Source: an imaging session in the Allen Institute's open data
# One motor cortex neuron moves a water port, and two others track its approach

In this session a mouse earned water with the activity of a single neuron in its motor cortex. Whenever that neuron became active, a motor stepped a water port toward the mouth. The most informative cells turned out to be two that had no control over the port. One became active when the port had covered about a third of its path, and the other when it was just past halfway. Both did so on trials that ended without water, and the second clearly did so when a different neuron was driving. The consequence of one cell's activity thus left the brain, passed through a machine, and reappeared in the same patch of cortex.

The controlling neuron's record is harder to read. Part of its apparent learning was recovery from a quiet spell. Its bursts showed little regard for the start cue. And in the last eight minutes, as its bursts spread out and the image dimmed, the mouse succeeded on roughly every other trial.

## The circuit and the task

The cells lay 125 micrometres deep in primary motor cortex, in upper layer 2/3, in an eight-month-old male mouse. Its excitatory neurons carried the slow calcium indicator GCaMP6s. The experimenter chose 21 of them to follow. Activity is given as ΔF/F, the fractional rise above a cell's resting fluorescence, so 1.0 is a doubling. The signals include some light from surrounding axons and dendrites, the neuropil.

Each trial began with the port withdrawn and a sound cue. Fluorescence above a fixed threshold in the chosen cell, the conditioned neuron, advanced the port in steps of 0.68 mm, after a lag of about a third of a second. The threshold was set near the cell's median fluorescence in the minutes before it took control. Nine steps within ten seconds brought the port into reach, and a lick then released water. That was a hit. After a hit, the next trial waited until the neuron had quietened.

Work with this task has shown that mice raise the conditioned neuron's activity within tens of trials, that most other cells change little, and that brief bursts do most of the driving (Daie and colleagues, 2026, bioRxiv preprint). Here, after one set-up trial, the experimenter tried three cells in turn. The first earned nothing in seven trials and the second earned two rewards in 26. The third, called the conditioned neuron from here on, earned 90 rewards in 145 trials over 26 minutes. The second false start provides a useful control, because it shows the same cells in the same task with a different neuron at the controls.

## Part of the apparent learning was a recovery

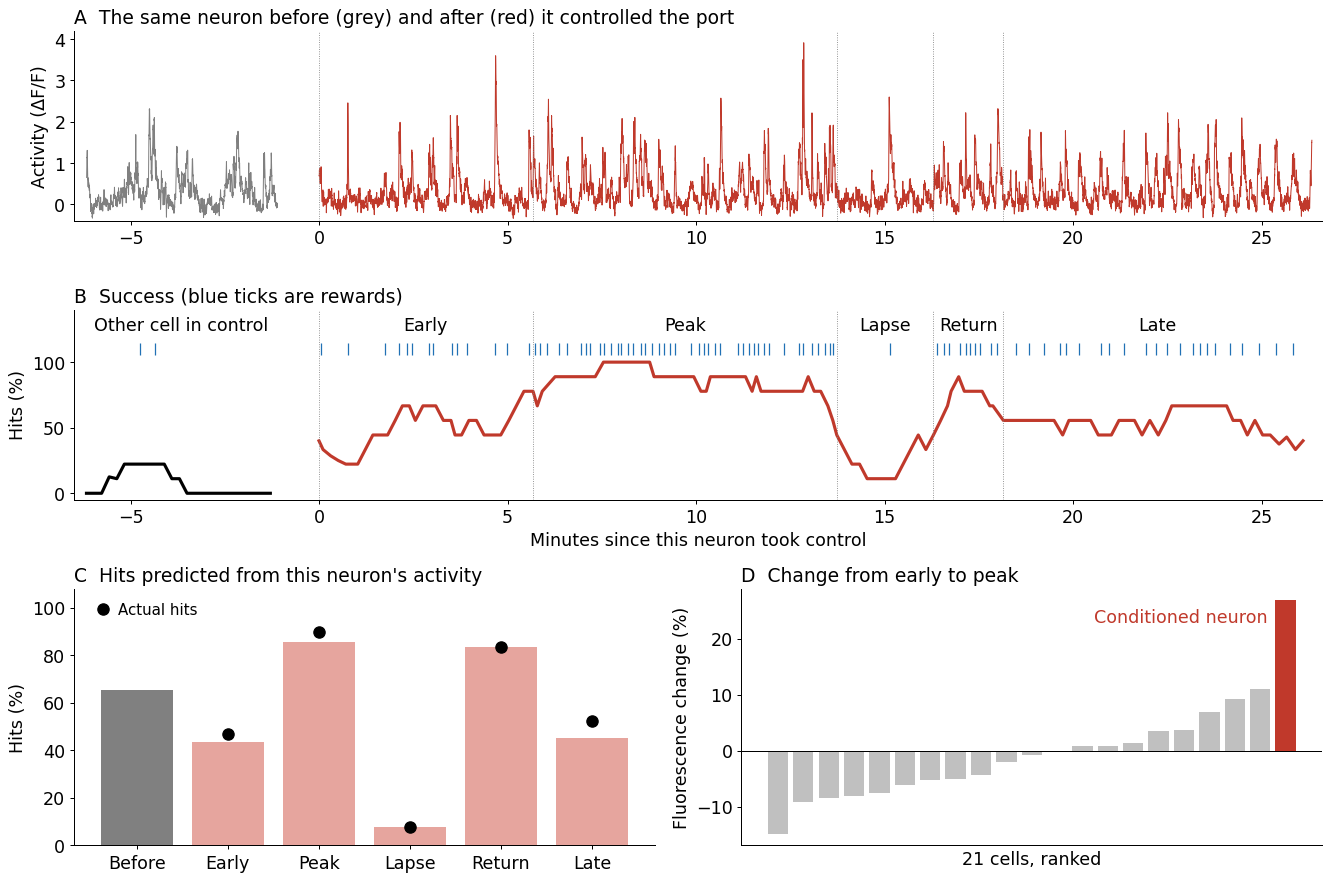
At first sight this is ordinary rapid learning. The mouse hit on 14 of the first 30 trials (47%) and on 43 of the next 48 (90%), which I call the early and peak phases. Between them the conditioned neuron's mean fluorescence rose by 27%, after allowing for a slow dimming of the whole field. The other 20 cells changed by a median of −1%, and none rose by more than 11%. The neuron burst more often, about four times a minute against fewer than two, counting events above 0.7 ΔF/F. Its bursts did not grow: their median height was 2.1 early and 1.5 at the peak.

The preceding five minutes change the picture. While the second candidate was failing to bring the port in, the future conditioned neuron was already bursting 3.2 times a minute. Its activity can be converted into the hits it would have earned, by a rule that reproduces 139 of the 145 real outcomes. Unconnected, it would have won 17 of those 26 trials (65%), close to its real 62% over the main block. That was no special talent, because its threshold was taken from those same minutes. With thresholds set the same way, the other cells would have won a median of 19. A neuron could win most trials simply by carrying on as before.

The early phase was therefore a trough, and part of the apparent learning was a return to a level the cell had held minutes earlier. Selection probably contributed, since a cell picked during a lively spell tends to be quieter afterwards. The second candidate's mean fluorescence fell by 36% once it was picked, and the conditioned neuron's fell by 22% over its first ten trials.

The peak phase did exceed the unconnected level, and the rise was largest in the one cell that mattered. Both facts fit reinforcement of an input that reaches this neuron and few of the others. But the phases are drawn from this cell's own successes, and one session cannot separate learning from an unusually good spell in a cell whose activity wanders.

## Its bursts came and went with little regard for the cue

The conditioned neuron usually won a trial in one push. On a typical hit, eight of the nine steps fell in the last two seconds. The push had no fixed delay from the cue. Had trials started at arbitrary moments, the same activity would have won 59% of them, against 58% predicted for the real start times. A small cue response, 0.14 ΔF/F, appeared during the runs of high success, but over the whole block it averaged only 0.03. This may reflect the choice of cell, since the published task favours neurons with weak cue responses. Success depended mainly on how often the neuron burst.

That rate could change abruptly. About 14 minutes in, straight after seven consecutive hits, the neuron nearly stopped bursting for two and a half minutes. The mouse hit on 1 of 13 trials, and then on 10 of the next 12. During this lapse the neuron's fluorescence fell by 26%, while the median of the other cells fell by 1%.

The image shifted sideways by about 3 micrometres at around that time, which could have cost some signal. Yet the neuron remained in view, because its one large burst in the lapse reached 2.6 ΔF/F, and the mouse collected that reward promptly. Mice are known to move between engaged and disengaged states lasting minutes, in step with arousal and movement (Hulsey and colleagues, 2024, Cell Reports). My guess is that the mouse temporarily dropped whatever posture or covert action drove this cell. No pupil or body record is available to check that.

## Two cells report how close the water has come

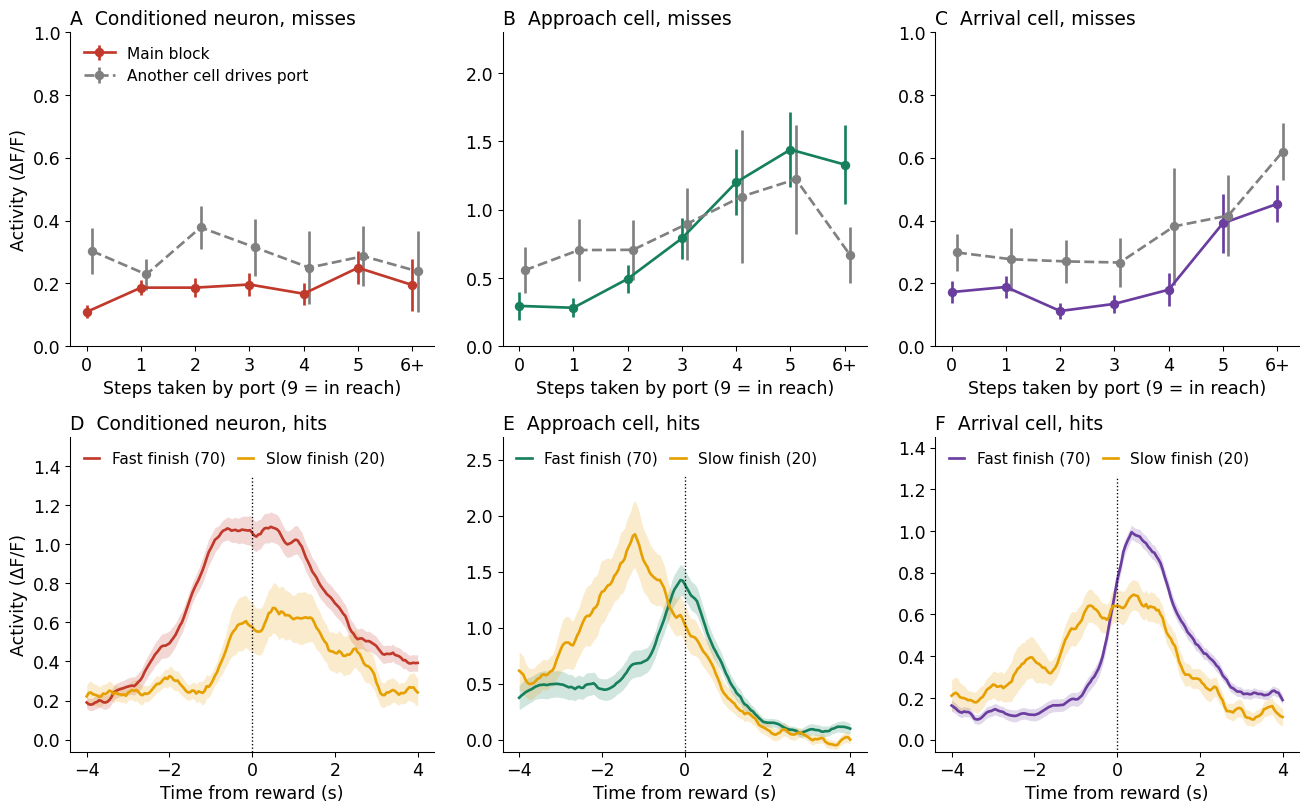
Missed trials separate the port's approach from drinking, because the port often stalled partway. Across 52 misses with no lick on the port, two of the 21 cells clearly followed its position.

The first, which I call the approach cell, averaged 0.34 ΔF/F while the port had taken no more than one step. It reached 0.97 at three or four steps, when the water was still 3 to 4 mm out of reach, and 1.25 beyond that. The second, the arrival cell, stayed flat at about 0.13 through the first four steps. It rose to 0.44 from the fifth step on, with less than 3 mm to go.

Elapsed time does not explain this. At the same moment in a trial, both cells were more active if the port was nearer (correlations of 0.30 and 0.33, each p < 0.001 against shuffled trials). The conditioned neuron itself showed no such relation on misses (0.07). The arrival cell also followed the port in the 24 misses of the earlier block (0.38, p = 0.001), so its response existed before the conditioned neuron took control. The approach cell leaned the same way there, but not reliably once its decline over that block is allowed for (0.21, p = 0.15).

Hits confirm that the two cells follow the port. On 70 hits the last three steps took a second or less. On these, the conditioned neuron reached half its rise about 1.6 seconds before reward, the approach cell about 0.6 seconds before, and the arrival cell about 0.15 seconds before, as the port came into reach. On the other 20 hits the port crept in, so it was close for longer. Now the approach cell reached half its rise about 2.1 seconds before reward and the arrival cell about 1.3 seconds before, both ahead of the conditioned neuron's final push. The two kept their order, and their timing stretched with the port's journey.

Neither cell is a simple gauge of distance. In the longer waits after drinking, with the port still parked at the mouth, both fell almost to rest, at 0.05 ΔF/F or less. The approach cell peaked before the water came. The arrival cell peaked about 0.4 seconds after it, during drinking. It rose on 86 of 90 rewards, by 0.70 ΔF/F on average, and this did not fade over the session. Motor cortex pyramidal cells have been reported to habituate to reward over a week of classical conditioning (Lee and colleagues, 2022, eLife). This cell's steadiness would suit a role in licking, although a single session is a short test.

In the published version of the task, a pole on the port lets the whiskers sense its approach. Whisker input with two different thresholds could produce these responses. So could two stages of getting ready to lick, including tongue movements that never touched the port. Brain motion did grow slightly as the port neared, from about 0.5 to 0.8 micrometres, which hints that the mouse was stirring. Allowing for that motion left both relations nearly unchanged, so they are unlikely to be image artefacts. Whether sensory or motor, such signals could tell the circuit that a burst has worked before any water arrives. That use is a guess.

## The machine created the conditioned neuron's strongest partnership

Over the main block, the conditioned neuron was more strongly correlated with the arrival cell than with any other, at 0.35. The typical pair of cells had a correlation of 0.01. One might take the two for members of a locally connected ensemble.

They behaved as partners only when the apparatus linked them. Away from rewards their correlation fell to 0.09, and in the earlier block it was 0.03. In that block the future conditioned neuron gave 16 bursts that neither drove the port nor fell near a reward. The arrival cell ignored them, changing by −0.04 ± 0.07 ΔF/F (mean and standard error). The approach cell did not respond detectably either, at 0.02 ± 0.14.

The likely path from one cell to the other runs through the motor, the port, and the animal's sensing and licking of it. A weak synaptic link cannot be excluded, but none is needed. Connecting a neuron to a device can change the correlations in a cortical circuit without any change in its wiring.

## Reward quietens half the cells until the next trial

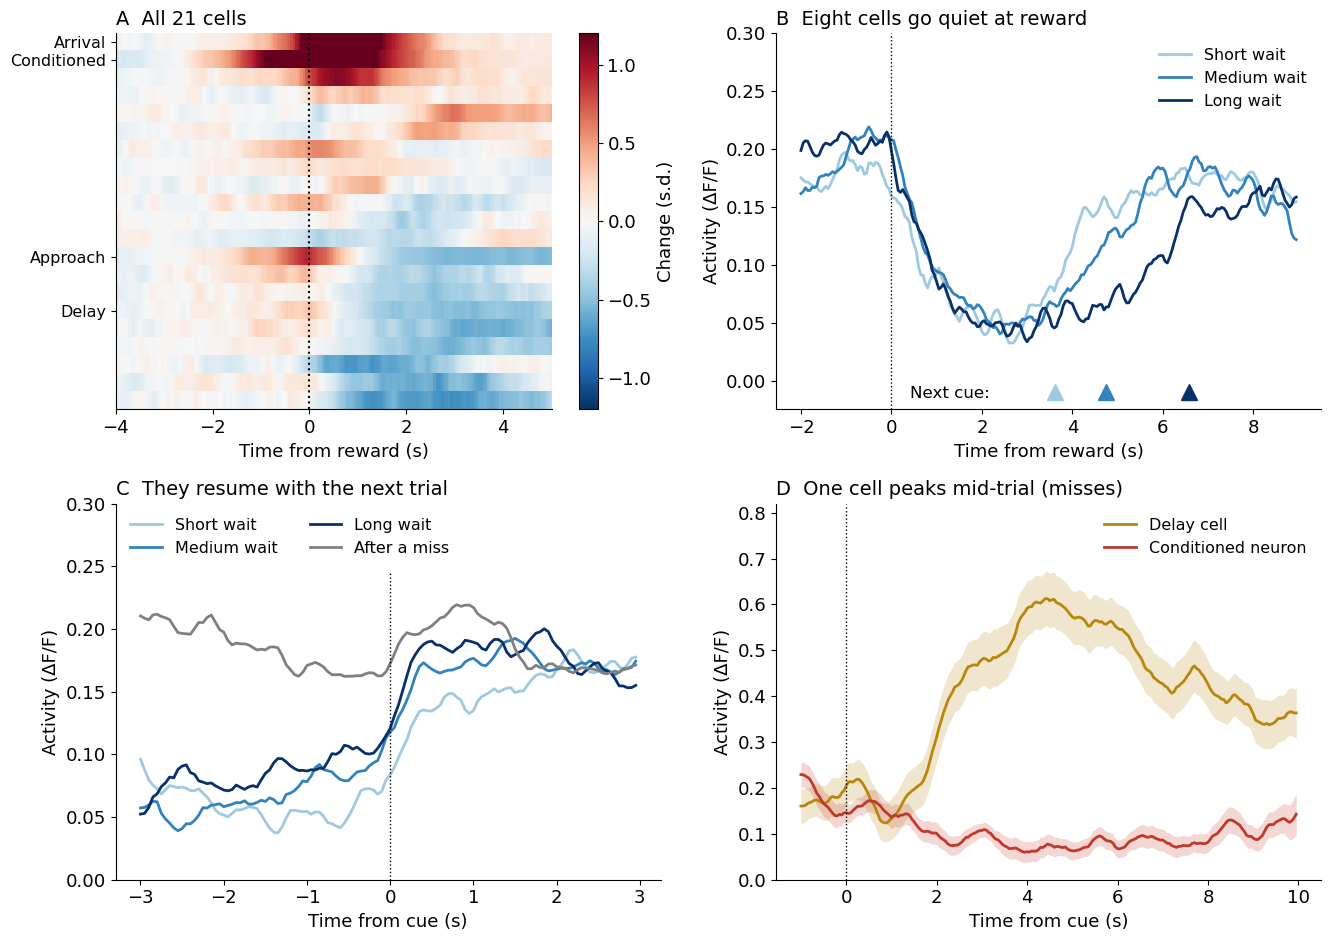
The most widespread response to reward was a fall. About two to four seconds after water, 10 of the 21 cells were reliably below their level earlier in the trial, and five were above it. Leaving aside the approach cell and the delay cell described below, the eight that fell went from an average of 0.19 ΔF/F just before reward to about 0.05 three seconds after.

This quiet period had no fixed length. When the next cue came early, about 3.6 seconds after reward, the eight were back at 0.15 by the five-second mark. When it came late, at about 6.6 seconds, they were still at 0.07 at that mark, although licking typically lasted only about two seconds. They drifted up a little during long waits, then stepped up within about half a second of the new trial's start. The step appeared after 84 of the 90 rewards and averaged 0.09. After a miss there was little to recover from: the same cells sat at 0.17 before the next cue.

This part of cortex thus seems to have two states, one while water is still to be obtained and another once it has been. Reward ends the first state, and the withdrawal of the port or the cue restores it. Running out of time does not end it.

Drinking moves the brain, but about 85% of the fall remained after allowing for measured motion. A passive blood-flow response to reward should not wait for the next cue. Neuropil is a more serious rival. The change was small and similar across cells, including some that rarely burst, so much of it may come from the surrounding fibres. In that case it describes a shared input to the region, perhaps related to attention or whisking, more than the firing of eight particular neurons.

## One cell is most active in the middle of the wait

One further cell followed time since the cue. On misses this delay cell stayed low for about a second and a half, climbed to a peak at 4.4 seconds, and declined while the trial was still running. It rose on 45 of 54 misses, by 0.38 ΔF/F on average. Elapsed time predicted about 8% of its variation in held-out trials, the most of any cell, and port position predicted none. It complements the approach and arrival cells, for which position mattered far more than time.

It was a poor clock on single trials, with the middle half of its peaks spread between about 3 and 7 seconds. In the earlier, mostly unrewarded block its average time course had a similar shape, but the rise was less than half as large and appeared on only 11 of 22 trials. It may reflect an expectation of water a few seconds after the cue, or a habitual movement made at that time. Either way, the local circuit carried information about the trial's timing that the conditioned neuron's bursts made little use of.

## Late in the session, a hit predicted a miss

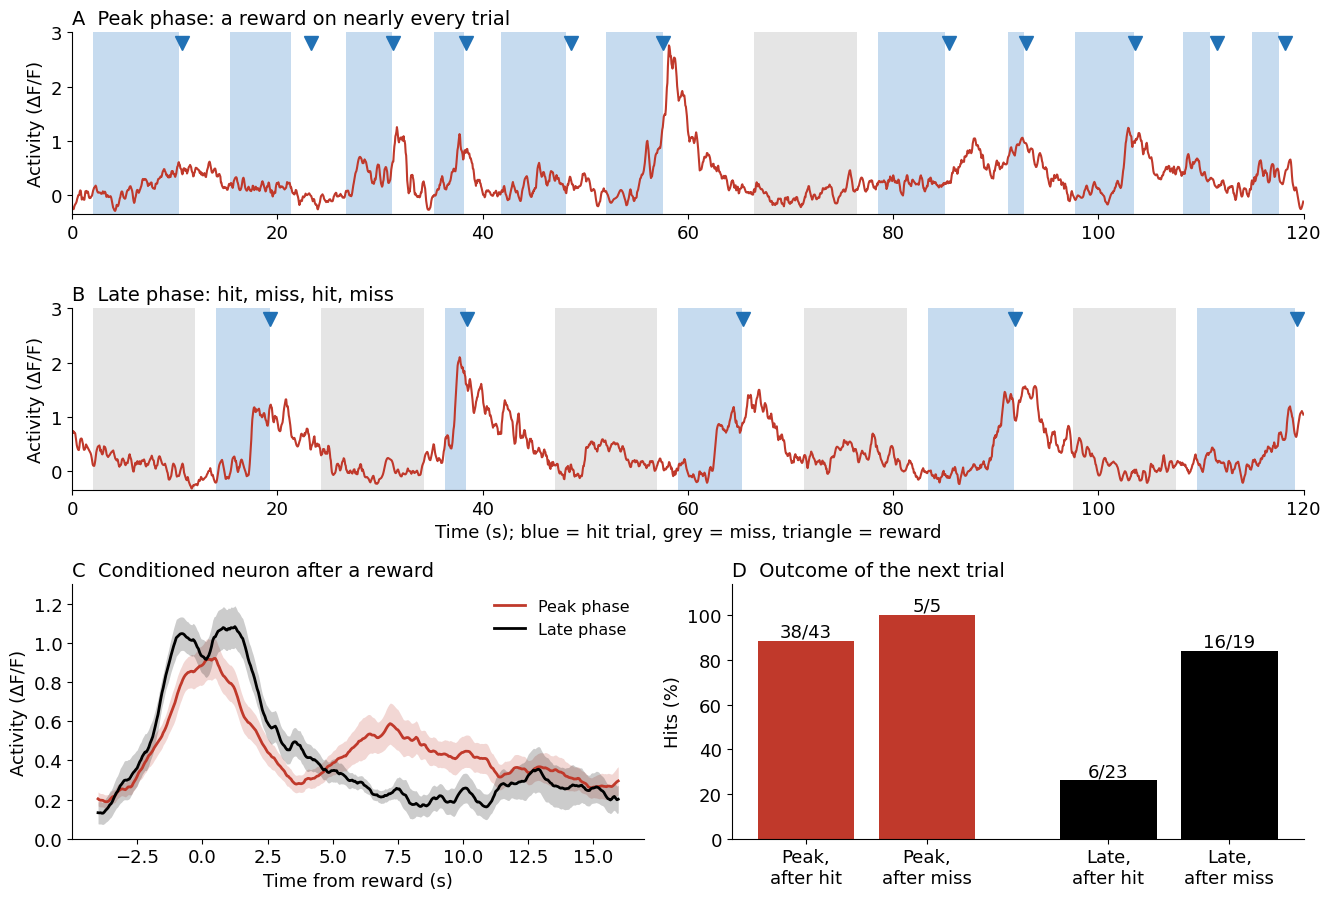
Over the last 42 trials the mouse hit on 22, which looks like a return to its starting level. The order was far from random. After a miss it succeeded on 16 of 19 trials (84%). After a hit it succeeded on only 6 of 23 (26%). The outcome switched on 32 of 41 occasions, a degree of alternation that shuffled sessions rarely matched (p of about 0.001, allowing for my choice of where the late phase began). In the peak phase, by contrast, a hit had been followed by another on 38 of 43 trials.

The conditioned neuron's bursts had not weakened. Around reward it averaged 1.02 ΔF/F late in the session and 0.86 in the peak phase. What it had lost was the follow-up. Five to eleven seconds after a reward it averaged 0.24, against 0.47 at the peak. Its bursts now came a median of 20 seconds apart, against 12. The next trial opened about five seconds after a reward and closed ten seconds later, so it often fitted entirely inside the pause. The following trial then caught the next burst.

Much of this pattern was probably optical. All 21 cells dimmed over the block, by a median of 18%, while the threshold stayed fixed. Modest activity that once moved the port no longer sufficed. With the brightness of the peak phase restored, predicted late hits rise from 19 to between 27 and 30 of 42, recovering roughly half of the drop. If trial starts are allowed to shift accordingly, the alternation nearly disappears, with about 63% success after a hit and 74% after a miss.

The pause is not a fixed recovery time of the cell, since the same neuron had burst again much sooner in the peak phase. A plausible cause is that a mouse with nearly 70 rewards behind it rested longer after each drink. Against a simple account by satiety, it still licked about 13 times per reward and made contact a median of 0.12 seconds after the port arrived, as quickly as at the start. The safest reading is that slower bursting, a fading signal and a fixed deadline together produced a pattern that looks like a strategy and need not be one.

## What this session adds

These are 21 hand-picked cells in one mouse, so the proportions should not be taken as a census of motor cortex. Within that sample, the jobs were clearly divided. One neuron supplied irregular bursts that moved the port. Two others reported successive stages of its approach, at least one of them whichever cell was driving. Another marked the middle of the wait, and a broad shared signal distinguished seeking water from having had it. The ingredients for learning from feedback were present side by side in layer 2/3. Whether they changed the conditioned neuron is less certain, because its threshold asked for little more than it already did.

